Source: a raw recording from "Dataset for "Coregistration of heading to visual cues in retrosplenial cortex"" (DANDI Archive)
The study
The authors image calcium activity in the posterior dysgranular retrosplenial cortex of awake, head-fixed mice inside a round, air-floated chamber with visual cues on its wall, and ask how this cortex aligns the sense of heading with visual landmarks. Local excitatory neurons, or axons from the anterodorsal thalamus or higher visual areas, are imaged.

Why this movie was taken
It is one of many recordings, not chosen for its content. Female mouse SKKS093 (file genotype: TITL-GCaMP6s, AAV-Syn-GCaMP6s in the anterodorsal thalamic nucleus); two-photon imaging (920 nm) of thalamic axons; stray labelled cell bodies or dendrites may show. GCaMP brightens when calcium rises. Left: fluorescence, fixed contrast. Right: dF/F against each pixel's 25th percentile, black -19.2% to white +219.7%. A motor turns the wall and floor around the mouse; the wall pattern of stars and bars repeats every 180 degrees. This is the first rotation block; cue positions are not recorded. Heading starts at 106 degrees; full turns end at 18.0, 36.2 and 54.2 s. Clip 0 to 59.6 s, 150 frames, four raw frames averaged in each, timed at 10 raw frames/s (the file states about 20). Pixels 1.82 µm. Sideways motion is corrected; focus shifts remain.

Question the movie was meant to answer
Does the fluorescence of the labelled axons vary as the chamber turns, and if so, where, when and how does it relate to heading?

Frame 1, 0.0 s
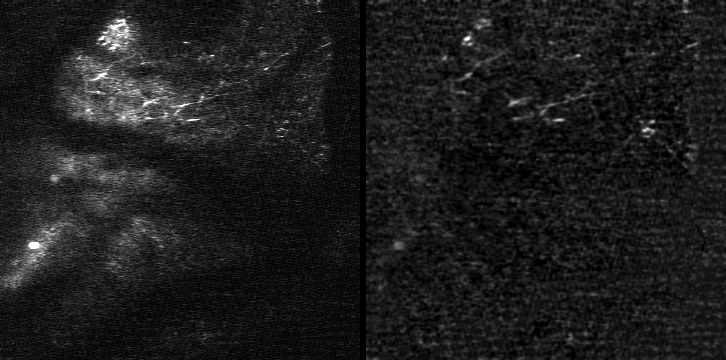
The labelled fibres are axons of anterodorsal thalamic neurons ending in retrosplenial cortex. In other work, many of these neurons are head-direction cells, each firing most around one preferred heading, so their axons bring a sense of direction to a cortex that also receives visual landmark input. Spikes open calcium channels along axons and at boutons, and GCaMP6s reports the calcium rise, lagging and outlasting the firing by around a second. Because the mouse is head-fixed while the wall and floor turn, its head gets no matching vestibular rotation signal, so visual motion, cues and floor contact must drive any update. The wall repeats every 180 degrees: an axon following the cues alone could peak twice per turn, one following a full heading once.

At 106 degrees, a minority of axons already carry raised calcium. A long, thin process with a side branch, several short segments and a few bouton-like clusters stand above baseline, while most of the dense, fluorescent axon patch around them does not. Dark bands crossing the tissue are probably shadows of surface vessels. These axons may prefer this heading, but spontaneous or arousal-linked firing, or a small focus shift, could look the same; repeated turns must decide.

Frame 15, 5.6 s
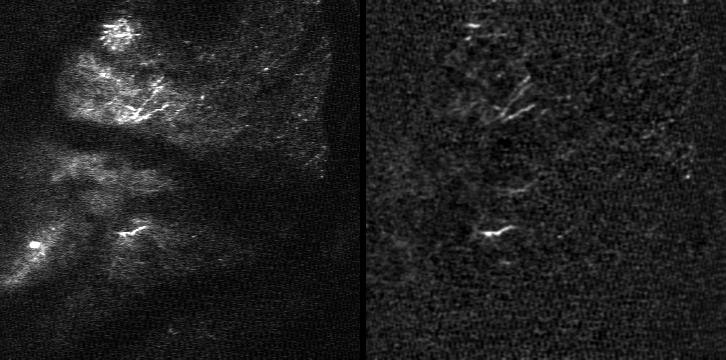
Activity has passed from one set of thalamic axons to another, as expected if differently tuned inputs take turns as heading changes. The chamber has moved about 114 degrees. The long branched process raised at the start faded within about 3 s, while short processes at the near edge of the patch held until about 3 s and then lost more than half their signal by 5.6 s; both declines fit GCaMP6s decay after firing drops at different times. Between 3.6 and 4.8 s, a fork of several branches in the dense patch, a short process in the rounded cluster and a separate axon beyond the dark band rose steeply. By 5.6 s the fork and the cluster process are dimming while the separate axon is at its brightest and a faint neighbouring segment has appeared, so they probably belong to different neurons with offset timing.

Most of the patch stays near baseline, which argues against a general arousal surge. A focus shift could contribute, since the bright compact body has also lost its slight early elevation. One pass cannot establish heading tuning; recurrence after 9 or 18 s would be informative.

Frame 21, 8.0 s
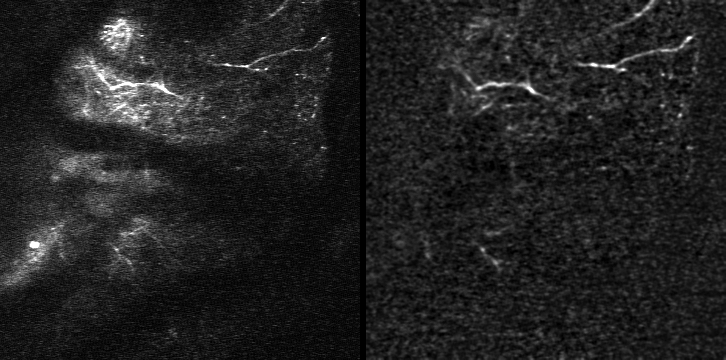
A third group of processes has taken over, continuing the handover between inputs as the chamber turns. The fork and the separate axon beyond the dark band fade over about 2 s, consistent with GCaMP6s decay. Between 6.8 and 7.2 s, a long branched process in the dense patch and another toward the far side of the field rise abruptly. Both strengthen by 7.6 s and stay high at 8.0 s, when a third process near the field edge has also brightened. Such a fast onset and slow loss would suit burst firing. Their near-simultaneous rise suggests branches of one axon or neurons with similar tuning; stray dendrites are also possible.

With steady turning, onset falls about 140 degrees into the turn. Finer branches near the fading axon change too, so a focus shift may contribute, but the patch and compact body persist, making it an unlikely sole cause. With no completed half turn, one-peak and two-peak tuning remain indistinguishable.

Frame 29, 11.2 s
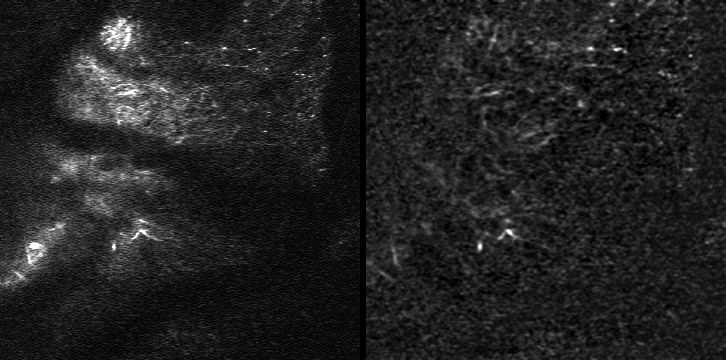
The third set of inputs has run its course, after a second wave of processes joined it. The two long branched processes stay strong to about 9.2 s, then fade, nearly lost by 10.8 s. Between 8.4 and 9.2 s, neighbouring branches in the dense patch, a straight process toward the rounded axon cluster, and bouton-like points near the far edge rise, then mostly weaken more slowly. With steady turning, the main processes are elevated for roughly 60 degrees, including GCaMP6s lag and decay. That fits overlapping heading preferences, but one pass cannot prove tuning. Part of the separate axon beyond the dark band also brightens again briefly near 8.8 s, about 3 s after its first peak, so that input may fire more than once within a turn.

The wall pattern should repeat near 9.0 s, yet third-group activity carries through without an abrupt reset. This hints against cue views alone setting it, although slow calcium decay would blur a reset.

By 11.2 s, a small fork beyond the dark band is bright. At the same moment a loop of labelled fibres comes into view against the compact body, which itself stays solid, and the texture of the surrounding tissue changes. The focal plane has therefore probably moved a little, so part of this late fork and of the fading elsewhere may not reflect firing.

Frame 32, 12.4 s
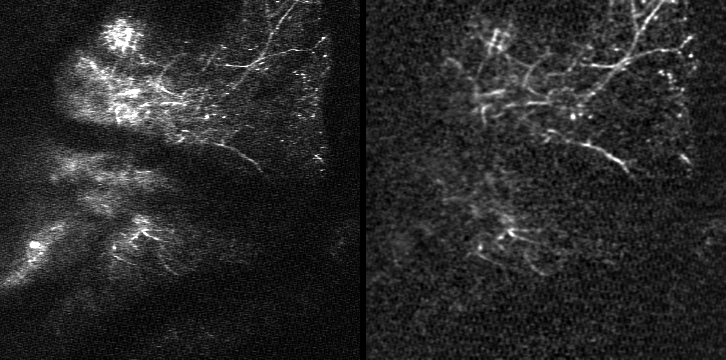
Many inputs now brighten almost together, a much broader recruitment than the earlier handovers. At 11.6 s most of the dense patch is still quiet; by 12.0 s a curved process along the dark band and scattered bouton-like points begin to rise. By 12.4 s that process is strong, a large branching tree toward the far edge has appeared, and thin branches stand out through the patch and the rounded cluster. The tree's limb toward the far side is the same process that led the third group and peaked at 8.4 s, now firing again after about 4 s, whereas its diagonal limb was silent then. Two crossing axons with different histories are therefore more likely than one axon. A shared arousal or movement-related drive is a plausible reason for them to rise together.

The loop of fibres beside the compact body fades by 12.0 to 12.4 s, so the focal plane was still moving as the recruitment began, and this may have helped reveal finer branches. The texture of unresponsive axons in the patch does not jump while the tree rises most, suggesting that real calcium entry contributes. The small fork persists across the change, slightly strengthening the case for activity there. This is about 250 degrees into the turn; a return one turn later would support heading tuning.

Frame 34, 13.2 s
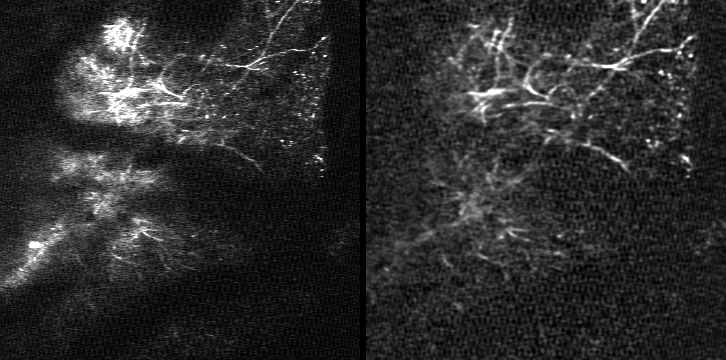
The broad recruitment is maturing rather than ending, with activity shifting among the recruited processes. The raised area is now two to four times that of the third group near 8.4 s. In the dense patch, a hooked branch and a thick, straight segment climb through 12.8 s to become some of the strongest inputs by 13.2 s, and thin branches linking them to the rounded cluster emerge. The process along the dark band weakens by about a fifth. Continued growth over 0.8 s fits ongoing firing plus the slow GCaMP6s rise, at about 265 degrees into the turn.

Within the apparent tree, the limb running toward the far side stays at its peak while the diagonal limb toward the patch begins to thin and dim. One axon's limbs would usually share spikes, so this supports two crossing axons, although loss of one limb from focus could add to it.

Beyond the dark band, the small fork fades as a diffuse mesh of fine branches appears by 13.2 s, and the tissue around the compact body brightens. A small focus shift may explain part of that exchange; the steadier rise in the patch is better evidence of calcium entry.

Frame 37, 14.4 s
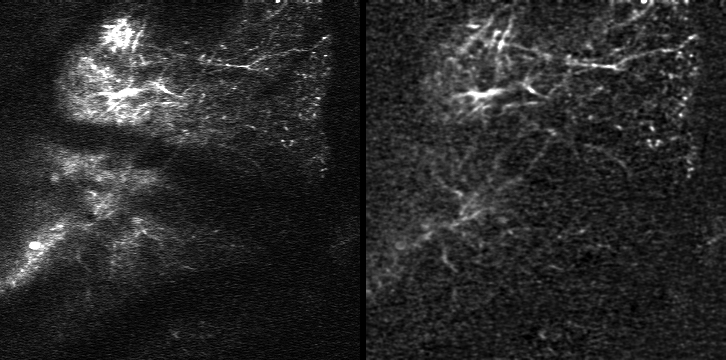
The broad recruitment is now breaking up, with some inputs falling silent while others hold. The process along the dark band declines steadily and is nearly lost by 14.4 s, a pace that fits GCaMP6s decay after firing stops. The outer part of the tree's diagonal limb halves in little more than 1 s and is mostly gone by 14.0 s, with its inner part following, yet the limb toward the far side takes about 2 s to halve and is still bright. In the dense patch, the thick straight segment stays among the strongest inputs while the hooked branch shortens to its base, and branches in the rounded cluster persist.

The texture of axons that took no part changes little over this interval, so a sudden focus change is unlikely. The different decline of the two limbs adds to the evidence for crossing axons with different firing, though a small tilt could still hide one limb. Such staggered endings argue against a single arousal surge as the sole cause.

Beyond the dark band the fork fades further, while a thin strand from the band toward the mesh becomes faintly traceable, too weakly to separate firing from focus. The chamber is near 290 degrees into the turn.

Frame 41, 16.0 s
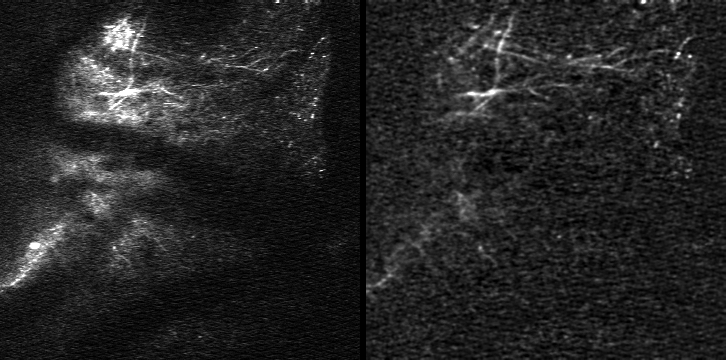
The broad recruitment has largely ended, leaving the thick straight segment as its slowest-fading input. The hooked branch dims gradually through 15.6 s and is a faint trace by 16.0 s, and the far-side limb also weakens, both consistent with GCaMP6s decay after firing falls. The thick segment keeps more than three quarters of its peak to 15.6 s, then drops to a little over half by 16.0 s. Its neuron therefore probably kept firing for about 2 s longer than its neighbours, or roughly 40 degrees of turn, as a broadly tuned head-direction input could.

By 16.0 s, a thin process visibly joins this segment to the rounded cluster, suggesting one branching axon or a stray dendrite. However, between 15.6 and 16.0 s the far-side limb is replaced by several finer branches and the bouton-like points at the field edge rearrange, so a focus shift probably revealed that link.

Beyond the dark band, the mesh fades, while a bouton-like spot brightens at 14.8 s, persists to 15.6 s and then nearly disappears, perhaps a brief local calcium rise. The turn is near 320 degrees, so no full-turn recurrence can be tested yet.

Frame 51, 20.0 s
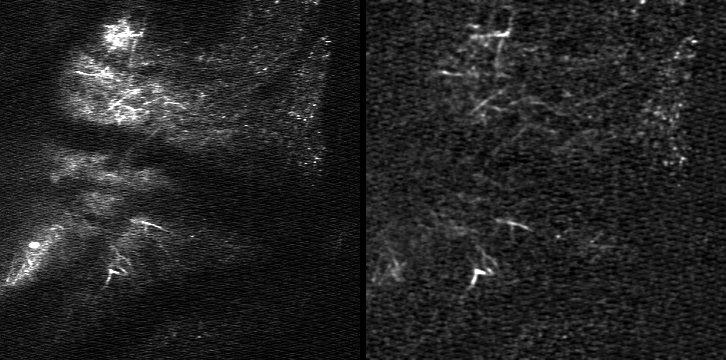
The slow-fading input has given way to others as the chamber completes its first turn. Between 16.0 and 16.8 s, the thick straight segment dims while the diagonal branch beside it strengthens and two short processes appear toward the dark band. These hold to about 18.8 s, then fade. The process leading to the rounded cluster remains visible to 19.2 s after the thick segment has faded, which weakens my suggestion that they are one axon.

Heading returns to its starting value at 18.0 s without an abrupt switch. Beyond the dark band, a curved process rises by 18.8 s and persists, the best candidate here for real calcium entry. From 19.6 s a kinked fork there is strong, along with segments in the patch and rounded cluster. However, the labelled tissue around the compact body resolves into separate fibres and the fine texture beyond the band changes at about 20 s, so a focus shift probably contributes.

The kinked fork lies well apart from the fork seen beyond the band at 11.2 s and has a different shape, so it is another process and says nothing about a half-turn repeat. The cluster process does overlie one that rose at 4.4 to 5.2 s. If they are the same axon, it has fired at about 40 and about 98 degrees of successive turns, a loose match at best.

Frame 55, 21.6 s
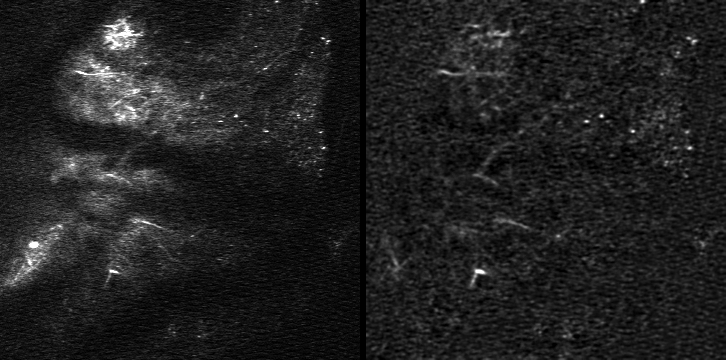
The group that came on around the start of the second turn is now winding down piecemeal while a few other inputs appear. The diagonal branch in the patch and the curved process beyond the dark band fade gradually, as GCaMP6s does when firing falls. The kinked fork keeps a bright base through 21.6 s, at about two thirds of its peak, although its finer branches dim from 20.8 s and are lost at the end. A smooth decline of this kind, without a sudden change in the neighbouring tissue after 20.4 s, makes a real calcium rise more likely than a fibre merely passing through focus.

A bent process crossing the dark band becomes clear at 20.4 s and holds, suggesting another sustained input. A few isolated bouton-like points toward the far side emerge at 21.2 s and strengthen. By 21.6 s, a segment in the patch lengthens just as finer texture there blurs, so a small focus shift probably contributes to these last changes. Heading is now about 70 degrees into the second turn, so the first-turn fork in the patch, which rose from 3.6 s, would be due shortly if tied to heading.

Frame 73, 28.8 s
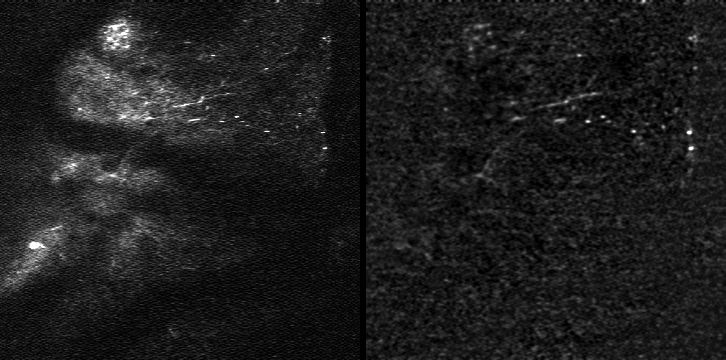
A new group of inputs takes over midway through the second turn, after the earlier ones fall silent. The kinked fork is nearly gone by 24.0 s and the patch segment is faint by 25.2 s, consistent with GCaMP6s decay. By 26.4 s, a long process rises along the far side of the dense patch; by 27.6 s it is strong, with a branched tip and neighbouring segments, and by 28.8 s it is dimming.

This process and its neighbouring segments retrace the long process that was already raised when the movie began, so the same axon or axons have probably fired again. It is not the branched process of the third group, which runs elsewhere in the patch and stays silent. The gap is about one and a half turns: raised and fading at the starting heading, then peaking near 190 degrees into the second turn, with no response near 9 or 18 s. That does not fit once-per-turn tuning, and a half-turn cue response would have had to fail twice. The first-turn fork in the patch also fails to return when due, near 22 to 23 s.

The bent process stays raised until about 28.8 s, aligning at 25.2 s with persistent bouton-like points, perhaps one beaded axon. Lasting roughly 165 degrees, it seems broadly tuned or unrelated to heading. At 28.8 s the tissue around the compact body changes slightly, so late dimming may partly reflect focus.

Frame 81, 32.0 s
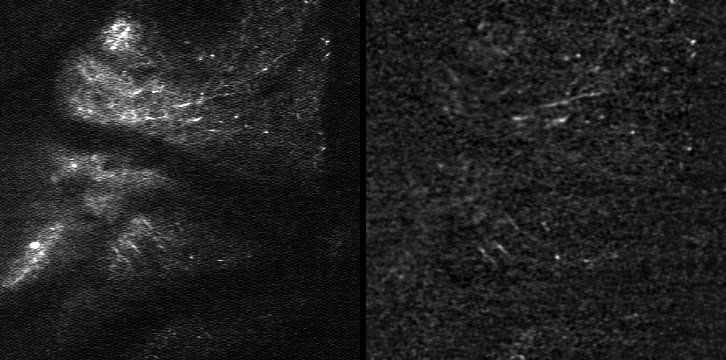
The long process in the dense patch is still active, so its dimming at 28.8 s was not the end of its response. It weakens further at 29.2 s, is strong again by 30.0 s, and fades after 30.8 s to a partial trace at 32.0 s. Renewed firing could explain this, but the tissue also moved in depth: by 30.4 s the patch falls below baseline while the rounded cluster and tissue around the compact body brighten together. The process standing out against that falling background supports real calcium in it, perhaps sustained over about 110 degrees.

Beyond the dark band, a short thick segment appears at 29.2 s, stays strong from 30.0 to 30.8 s, then gives way to several parallel fibres as focus changes again. It may be a brief burst, or a fibre passing through focus.

The broad recruitment of the first turn, due near 30.5 s, does not visibly recur. That weakens simple heading tuning for those axons, but the focus shift prevents a fair test.

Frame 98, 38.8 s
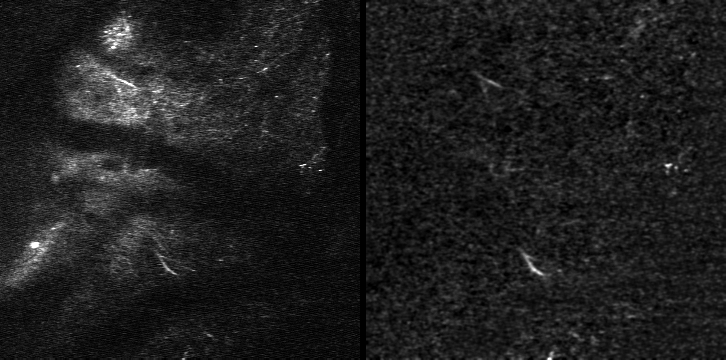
Activity moves between inputs as the second turn ends, without a reset at 36.2 s. At 33.2 s, several branches in the dense patch, among them the long process still active from 26.4 s, and a short process in the rounded cluster are raised; the patch branches then fade piecemeal. The cluster process weakens at 34.4 s, is strong again at 35.2 s and is lost by 37.6 s, suggesting two bursts. It overlies the cluster process raised at about 20 s, so this input has probably fired near 40, 294 and 342 degrees within one turn, which is hard to reconcile with a single preferred heading. This gathering, about 300 degrees into the turn, involves mostly other processes than the first turn's broad recruitment, so it is a poor candidate for its return.

From 36.8 s a fork in the patch, faintly traceable since 34.4 s, is strong, and by 37.6 s so is a curved process beyond the dark band. The fork then dims while the curved process strengthens, so they probably belong to different neurons. No sudden texture change marks their onset, favouring calcium entry, although slow movement in depth may contribute.

The curved process appears about one turn after the one seen at 18.8 s, but it lies in a different place and does not overlap it. The two are separate axons, and the earlier one stays silent here, so this is not a recurrence.

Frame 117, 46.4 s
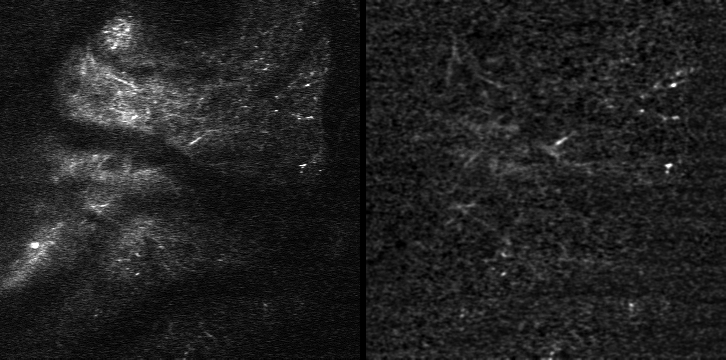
One thalamic input now repeats at nearly the heading where it fired before, while others fire again at headings that do not match. A fork with several branches in the dense patch flares by 40.0 s as the curved process beyond the dark band peaks, has weakened by 41.2 s and is almost gone by 42.4 s. Its branches fall on those of the first-turn fork, so this is probably the same axon, peaking about 85 degrees into this turn against 98 degrees in the first. It was silent when due in the second turn, so heading-linked firing would have to be unreliable. The accompanying curved process is not the separate axon that followed the fork in the first turn; that one stays silent.

From 41.6 s a forked process along the dark band and beaded fibres toward the far edge become strong, near 125 degrees. They occupy a different place from the third group of the first turn, so this is no return of it. They fade unevenly, and one short limb of the band fork brightens again by 46.4 s, probably renewed firing.

The patch fork of 37.2 s also returns weakly at 44.4 to 45.2 s, about 150 degrees after its first peak, which neither one nor two responses per turn would predict. A small branched process beyond the band is clear from 44.0 to 45.6 s.

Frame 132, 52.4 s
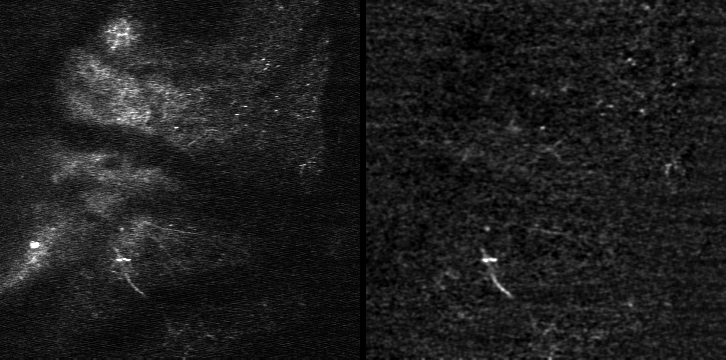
Several thalamic inputs rise together again, but this is not a return of the first turn's broad recruitment. By 47.2 s, about 220 degrees into the third turn, two aligned segments beyond the dark band have lit up abruptly. By 48.4 s a fine strand links them, suggesting one axon, and more branches join along the band and toward the far edge. The heading is close to that of the first wave, near 250 degrees, yet the raised area is well under half as large and the processes are almost all different, while the first wave's axons stay silent. A shared heading therefore does not explain both; shared arousal or movement-related drive remains possible.

Two of these inputs have fired before. The brighter of the aligned segments partly overlies the curved process of 18.8 to 21 s, which came on near the start of its turn, roughly half a turn away in heading. The fork along the band, strong at 42.4 s and raised again at 46.8 s, peaks a third time at 48.8 s, having now fired near 126, 214 and 252 degrees of one turn. Repeated bursts across so many headings argue against a single narrow preference for that axon.

The wave ends unevenly. The axon beyond the band declines from about 48 s, while the fork holds to 50.4 s before nearly disappearing, as expected for GCaMP6s decay after firing stops at different times. Only the tissue around the compact body changes texture at the onset, so focus is unlikely to explain the whole wave. By 52.4 s, a short segment and curved process beyond the band are bright.

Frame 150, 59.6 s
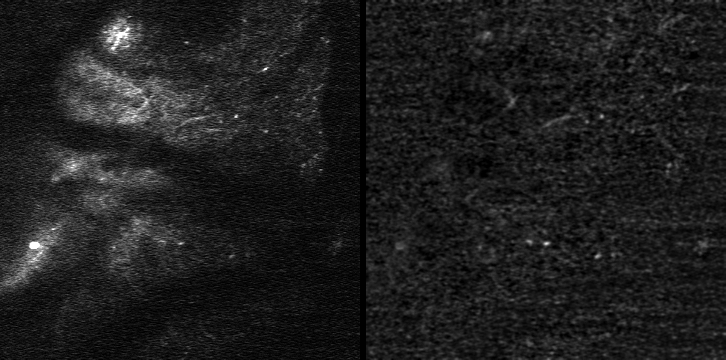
The thalamic inputs carry activity across the end of the third turn without a reset at 54.2 s. The curved process and short segment beyond the dark band peak together near 52.8, 55.2 and 57.6 s, dip together between, weaken from 58.4 s and are lost by 59.6 s, so they are probably one axon firing in repeated bursts over about 100 degrees, although movement in depth could shape the dips. A curved process has now been active there around the start of three turns, but each time in a different place: they are three different axons, so this is no evidence for once-per-turn firing.

By 53.6 s, the fork along the dark band flares with bouton-like points at the far edge, then fades by 57.2 s, as GCaMP6s does after a burst. It is the fork that peaked at 42.4, 46.8 and 48.8 s, and this fourth peak at 54.0 s, near the starting heading, shows that its firing follows neither one heading nor a half-turn cue. The row of bouton-like points that emerges at 56.0 s falls on the points that first rose at 21.2 s. They return about 30 degrees earlier in the turn, two turns later, having been silent in the third turn, so they are at best an unreliable match.

The patch fork that peaked near 98 and 85 degrees in the first and third turns does not return by 59.6 s, so tuning remains unproven. The rounded cluster brightens and the patch changes texture from about 57.6 s, so focus probably contributes to these last changes.

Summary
Anterodorsal thalamic axons, many of them carrying head-direction signals in other work, bring a sense of heading to retrosplenial cortex. GCaMP6s reports their firing as calcium rises that decay over seconds. Here small groups of processes took turns being active while most of the labelled patch stayed near baseline. A fork and a separate axon rose from 3.6 s, and long branched processes from 6.8 s. A broad recruitment, far larger than any other event, peaked around 12.4 to 13.6 s and broke up unevenly by 16 s. Other inputs followed as the second turn began, including a curved process at 18.8 s and a kinked fork at 19.6 s. A long process, raised when the movie began, rose again from 26.4 s and was still partly raised at 32.0 s. In the third turn the first fork flared again by 40.0 s, and a fork along the dark band fired four times between 41.6 and 56 s. Activity had mostly faded by 59.6 s. Focus shifts, clearest at 29.4 to 31.8 s and near 58 s, shaped some of these changes.

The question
The movie answers this partly. Fluorescence clearly varies: different processes in the patch, beyond the band and toward the far edge rise at different times (compare 0.0, 12.4, 20.0 and 32.0 s). A consistent link to heading is not shown, although the chamber turned steadily at about 20 degrees per second. Overall, the pattern of active axons is no more alike one turn apart than at neighbouring delays. The best recurrence is the patch fork, peaking 98 degrees into turn one and 85 degrees into turn three, but silent in turn two. A row of bouton-like points rose about 65 degrees into turn two and 36 degrees into turn four, but not in turn three. Other axons fired again at unmatched headings: the band fork near 126, 214, 252 and 357 degrees, and another patch fork near 21 and 173 degrees. The curved processes beyond the band at the start of each turn are three different axons. No regular half-turn response appears. Three turns and focus shifts cannot rule tuning out; the internal heading may also have drifted or lost directional precision. In other work, thalamic head-direction networks drift when visual cues are absent (PMC10060160), and in rats under disorienting rotation these cells keep firing with less directional specificity, while visible landmarks help keep preferred directions stable (PMC9770022).

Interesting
First, the broad recruitment at 12.4 to 13.6 s happened once. Smaller gatherings near 33.2 and 47.2 s used mostly different processes. Arousal or movement may have driven it, since no heading brought it back, though focus changed when it was due in turn two. Confidence is moderate that it did not recur, low about the cause. Recording pupil and locomotion over many turns, with a calcium-insensitive red reference, would test it.

Second, several axons fired in repeated bursts separated by about 2 to 8 s, such as the band fork and a process in the rounded cluster (about 33 and 35 s), and the bent process stayed raised from 20.4 to about 28.8 s. This could reflect bouts of behaviour, unstable internal heading or several axons merging. I am fairly sure of the repeats, unsure of the cause. Rotations at several speeds would separate time from angle.

Third, limbs of one apparent tree behaved differently: the far-side limb fired at 7.2 to 9.2 s with the diagonal limb silent, both rose at 12.4 s, and the diagonal's outer part fell about twice as fast. Crossing axons seem likeliest. Confidence is moderate. Sparse labelling with volumetric imaging would trace each limb and also distinguish stray dendrites.

